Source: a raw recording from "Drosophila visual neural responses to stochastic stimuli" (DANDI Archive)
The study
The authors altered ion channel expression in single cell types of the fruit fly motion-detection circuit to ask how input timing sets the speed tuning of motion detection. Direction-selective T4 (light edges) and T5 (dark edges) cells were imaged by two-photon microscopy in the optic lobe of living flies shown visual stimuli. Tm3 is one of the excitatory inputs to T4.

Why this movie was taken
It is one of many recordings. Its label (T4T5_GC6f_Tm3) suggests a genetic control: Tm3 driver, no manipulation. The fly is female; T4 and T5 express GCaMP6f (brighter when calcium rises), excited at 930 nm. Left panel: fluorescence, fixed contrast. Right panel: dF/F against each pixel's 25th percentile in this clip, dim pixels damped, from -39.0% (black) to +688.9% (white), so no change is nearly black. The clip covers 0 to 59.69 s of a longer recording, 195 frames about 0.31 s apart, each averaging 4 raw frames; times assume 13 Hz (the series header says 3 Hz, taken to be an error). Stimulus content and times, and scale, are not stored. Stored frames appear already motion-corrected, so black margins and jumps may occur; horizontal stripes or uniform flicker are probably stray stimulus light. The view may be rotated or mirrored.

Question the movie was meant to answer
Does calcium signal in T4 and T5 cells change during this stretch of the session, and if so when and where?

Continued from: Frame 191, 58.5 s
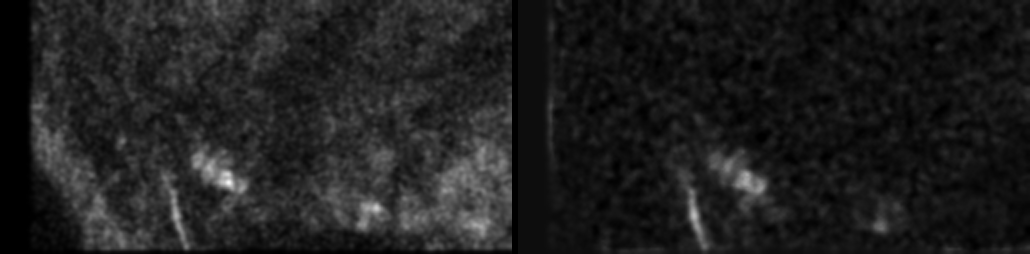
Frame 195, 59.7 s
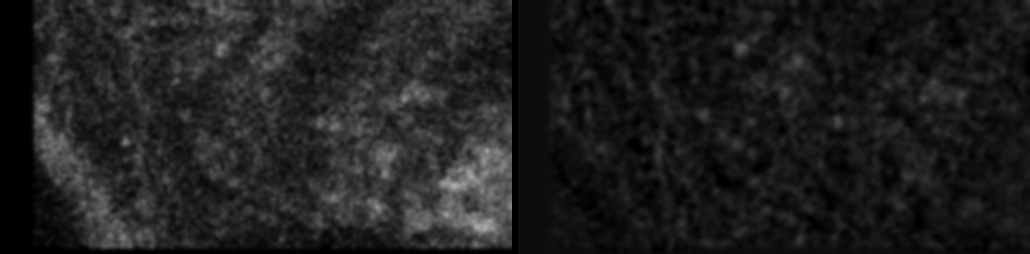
T4 and T5 cells carry this last strong episode to its peak and then let it fade, all in about 1.2 s. By 58.8 s the cluster in the dim neuropil has extended at one end into a tapered wedge with its brightest puncta along one margin, and a second limb shows beside the dimming straight process. This is nearly the shape and order seen between 10.2 and 10.5 s, so the same columns were probably crossed in the same direction, with a weaker response. The cluster shrinks to a tip punctum and a short band by 59.1 s, a faint remnant by 59.4 s, and grain by 59.7 s. The group across the field only spreads weakly, then fades.

The straight process dims while the cluster is still growing, as it did in the first episode. That weakens the idea that both belong to the same cells, unless thin fibres clear calcium sooner. Falling excitatory drive and calcium clearance would explain the fading, and the resting structures are steady. A thin process and punctum bright only at 59.4 s, and a few faint spots farther into the neuropil at 59.7 s, hint that weak activity was moving on as the clip ended.

Over the minute, calcium rose in local episodes near 8-13, 22-24, 26-36, 46-48 and 58-59 s. The glow in the tissue-free corner and sister recordings tie most of these to changes in screen brightness, but edge motion itself remains inferred.

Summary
T4 and T5 cells compare light or dark signals from neighbouring points in space. In other work, preferred-direction motion depolarises them and calcium enters; GCaMP6f reports that rise. Here the cells rested near baseline until about 8 s, then small groups of neurites became active. From 10.5 to 12.9 s, activity passed between neighbours in two separate patches, with a beaded process lit beside one of them, and left through the field's margin. A second, abrupt episode rose at 22.5 s, peaked near 22.8 s, moved in the same sense and faded by about 24 s. A third began around 25.8 s, surged from 31.7 s, and from 34.2 s swept the opposite way, from the margin inward, to a broad peak at 35.7 s; it was gone by 36.6 s. Small sites responded at the margin at 46.2-46.5 s and near the opposite border at 48 s. A final cluster, in the same place as at 10.2 s, rose by 58.5 s and was almost silent by 59.7 s. Excitatory drive ending, followed by calcium clearance, would explain the returns to rest. Tissue slip near 10.5 s and 31-34 s and a loss of focus at 30.5 s make some amplitudes uncertain, but the resting structures show focus was steady through the other main changes.

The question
Yes: calcium changed, in local episodes near 8-13, 22-24, 26-36, 46-48 and 58-59 s, separated by quiet. The movie answers when and where within this field clearly, but the sizes, cell types and causes only partly. At 0.0 and 59.7 s the cells are near rest. At 11.1 s puncta, a process and a distant patch are active together; at 22.8 s a cluster and a distant group are. At 35.7 s a broad field of puncta lies largely between the two bands used earlier. Glow in the tissue-free corner, probably stray screen light, roughly doubles and falls back during the minute, so the faint rise of the whole field is partly not calcium. The local rises of several hundred percent are. Because this glow rises around the first and last episodes and falls around the second and the 46-48 s responses, and four sister controls share the schedule, bright and dark edges are likely stimuli. I cannot separate T4 from T5 or prove motion without stimulus records. One recording also cannot show what Tm3 contributes.

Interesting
1. Separate sites often became active together (10.5-12.9, 22.5-22.8, 32.0 and 58.5 s). They lie in different bands of what is probably lobula plate, so they could be terminals in two direction layers, or linked compartments of the same cells. I am confident of the co-activation but not of the link. Sparse labelling with volumetric imaging, or photoactivating GFP in one site to trace its cells, would test it.

2. Activity swept outward at 10.5-12.9 and 22.5-23.4 s but inward at 34.2-36.3 s, in largely different bands, and four controls also reversed near 32-37 s. Each lobula plate layer prefers one direction [PMC7069908], so a reversed stimulus would recruit other layers. I am fairly confident of the reversal and less so of the layers. Edges of known direction and polarity, with a layer marker, would settle it.

3. The cells were silent at 14-20 and 37-43 s although the corner glow stayed high. If that is screen light, T4 and T5 here ignore steady brightness, as motion detectors should. Only weak responses could hide on this scale. Recording the screen with a photodiode during static bright, static dark and moving stimuli would test it.

